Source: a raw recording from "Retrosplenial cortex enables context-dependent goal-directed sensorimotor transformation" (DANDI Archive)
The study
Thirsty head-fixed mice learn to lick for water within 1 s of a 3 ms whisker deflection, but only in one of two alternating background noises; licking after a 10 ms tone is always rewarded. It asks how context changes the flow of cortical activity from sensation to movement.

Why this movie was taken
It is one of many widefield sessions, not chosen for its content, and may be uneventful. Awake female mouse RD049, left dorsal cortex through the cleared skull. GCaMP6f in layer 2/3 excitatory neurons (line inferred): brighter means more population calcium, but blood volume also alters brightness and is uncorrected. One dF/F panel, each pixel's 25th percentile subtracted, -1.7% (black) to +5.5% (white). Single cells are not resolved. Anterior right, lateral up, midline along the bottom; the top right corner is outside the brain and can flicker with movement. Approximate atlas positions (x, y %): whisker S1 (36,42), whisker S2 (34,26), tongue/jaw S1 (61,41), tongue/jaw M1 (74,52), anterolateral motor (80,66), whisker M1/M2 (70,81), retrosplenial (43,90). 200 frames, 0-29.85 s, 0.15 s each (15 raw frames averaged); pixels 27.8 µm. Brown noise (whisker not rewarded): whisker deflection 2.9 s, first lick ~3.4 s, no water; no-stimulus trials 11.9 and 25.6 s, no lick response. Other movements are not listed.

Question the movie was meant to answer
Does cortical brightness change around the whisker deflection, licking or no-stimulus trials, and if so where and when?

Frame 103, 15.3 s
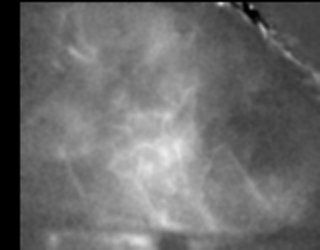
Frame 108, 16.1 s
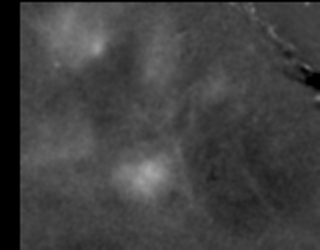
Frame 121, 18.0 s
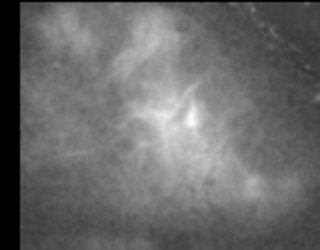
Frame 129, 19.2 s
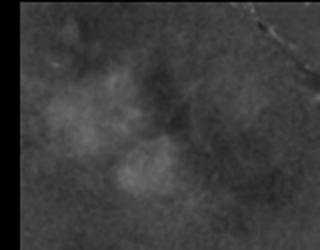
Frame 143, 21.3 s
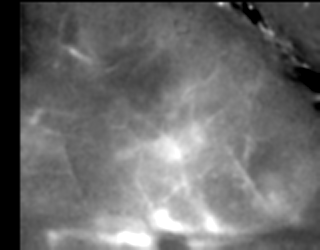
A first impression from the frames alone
The limb blood response seems to be gated by a slow vascular state: the same vessels stay bright while a trough is missing, then turn dark abruptly. Seen: the same tree is dark after limb firing at 4.3-5.1, 9.3 and 22.6-23.9 s. In the sheets it is never clearly dark from 14.4 to 22.1 s, and it is bright at 15.3, 17.0-18.0, 20.4 and 22.1 s. Strong limb firing at 15.3-15.6 s falls in this period and is not followed by the branching trough seen after the other limb bouts. Established: arousal and vasomotion change arterial diameter over seconds, and dilated vessels absorb more light. Inference: a several-second constricted state may have blocked or cancelled the expected hyperaemia, so the missing trough need not mean that hindlimb firing fails to recruit blood. If so, haemodynamic error in this uncorrected signal depends on state, and a fixed-lag correction would fail. Displacement of the tree relative to its baseline position is the main alternative.

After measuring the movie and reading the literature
Missing vessel darkening followed a smaller activity bout
Surface blood vessels over the limb cortex of this mouse did skip their usual darkening after one burst of activity, but that was the smallest of five bursts and started from the same vessel brightness as the others, so the clip gives no evidence for a special blocking state.

What speaks against my own reading comes first. A fixed-lag blood response to movement fits this clip but not the second session of the same mouse (R2 0.01) nor RD054 or RD040; beyond the main clip it beats shifted controls only in the two GFP clips. Movement and limb firing cannot be told apart by rank here, since the integral of either orders the five troughs perfectly. I therefore claim only that the missing trough needs no gating in this clip.

The first reader saw a Y-shaped vessel tree over limb and tongue/jaw cortex that darkens after some bursts but stays bright from about 14 to 22 s, then turns dark. They proposed that a constricted state blocked the blood response to the 15.3 s burst. The observation holds. Vessel minus flank averages +0.35% dF/F in frames 97-140 and falls to about -1.07% at 22.65 s, far outside displaced masks. A mask built only from the bright window marks the same vessels, and the pattern does not move between quiet bright and dark periods.

The gating reading is not supported. The tree sits at +0.25 to +0.39 before every bout, including the one with the deepest trough. It is the resting level, and looks bright because each pixel's 25th percentile is subtracted. What differs at 15.3 s is bout size: smallest in movement area (0.46 against 1.07-3.06) and limb integral (1.83 against 3.1-4.2). Trough depth follows size in 5 of 5 bouts, and in 11 bouts from two sessions (rho -0.93). Gating predicts a positive link between prior brightness and trough; in this mouse it is weak or negative (-0.10 to -0.90 by threshold and session), although the narrow range leaves little power and one other mouse, RD040, gave +0.61 at one threshold.

A movement kernel fitted with 13.5-21.2 s left out predicts +0.33 there, observed +0.34. One limb-calcium kernel does not, but that signal is altered by the same vessels. So the claim that a fixed-lag correction must fail is not established by this clip; the failure of my kernel elsewhere leaves the question open.

Blood absorption is sufficient to reverse vessel brightness: one GFP mouse shows it in two clips.

Seen: the reversal and the missing trough after 1 of 5 bouts. Untested: vessel diameter, arousal, real movement, cause. Averaging and the 30 s percentile set the display level but cannot make the difference between bouts.

The passages of the source paper I read do not treat vessel signals. Movement-linked pial dilation, its growth with duration and its effect on GFP are known. It is a caution about uncorrected data, not a new finding.

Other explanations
1. Slow constricted state that gates hyperaemia (first reader): about 10%. It predicts that brighter vessels beforehand give shallower troughs (positive rho). Main clip: -0.10, -0.30 and -0.90 by threshold, all n=5; 11 bouts -0.49, p 0.13. Second session -0.26. GFP clips: +0.04 and -0.10 at threshold 1.0; -0.90 and -0.30 at 0.7. Evidence in its favour: +0.61 in RD040 at 0.7 (n=7) and +0.50 in one GFP clip at 1.3 (n=3). A state invisible in vessel brightness (pupil, neuromodulator) is untested.

2. Movement-independent weak coupling to limb firing: about 10%. A limb-calcium kernel overpredicts darkening in the gap (-0.08 against +0.34; held-out RMSE 0.49), but limb brightness is altered by the same vessels and its integral at 15.3 s is about half of the others (1.83 against 3.1-4.2).

3. Spontaneous vasomotion that happened to oppose the 15.3 s response: about 8%. Not excluded by one missing trough; no recording of it.

4. Displacement of the tree: about 2% for the sustained contrast (best shift mostly zero in quiet frames). It does contribute during bouts.

The 25th-percentile baseline sets the zero (25th percentile of v-f -0.13, median +0.20), so "bright" is not evidence of active constriction; this belongs to the leading explanation.

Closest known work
Nearest: PMC8802326 (opened, passages). Same: short twitches and longer movements dilate somatosensory vessels, and the response grows with event duration. Differs: growth is attributed largely to slow veins and brief twitches give robust responses, so the near-absent response at 15.3 s does not fit it fully.

PMC12119086 (opened, passages): GFP fluorescence in mouse cortex changes with locomotion and stimuli and is related to vessel dilation. Differs: trial-averaged, mainly two-photon.

PMC7556878 (opened, passages): locomotion rapidly dilates pial arterioles; green fluorescence is corrected for blood volume. Differs: direct diameters.

PMC9010417 (opened, passages): more locomotion at stimulus onset gives larger haemodynamic responses; the two add linearly. Differs: whisker stimulation, spectroscopy.

PMC9780254 (opened, passages): sustained stimulation enlarges arteriole dilation. Differs: 5 s against 30 s.

PMC10592480, PMC7758068, PMC10352318 (not opened, abstract openings only): behavioural or arousal state alters neural and haemodynamic signals.

Left as new: nothing established; only the single-bout example.

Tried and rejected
Run: separate bright-frame mask and 48 displaced masks; shift search of the tree pattern; limb and squared-movement kernels, gap held out; other movement proxies; leave-one-bout-out: movement beats limb calcium by trough error in 3 of 5 bouts and by RMSE in 5 of 5 - my first report wrongly said 4 of 5; bouts and kernels in all six movies at three thresholds; duplicates and clipping.

Rejected: a general fixed-lag movement kernel, because it fails in 3 of 5 other movies; separating movement from limb firing by rank.

Not possible here: raw registration, pupil, reflectance, 405 nm, body video, whole session.

Processing: 15-frame averaging and 0.8 px smoothing cannot make a level lasting seconds, though they blur motion in bouts. Percentile subtraction over a 30 s excerpt sets what looks bright or dark, but not the difference between bouts. 0.8% of values are black-clipped over the clip; the deepest troughs could be underestimated. The excerpt gives only five bouts.

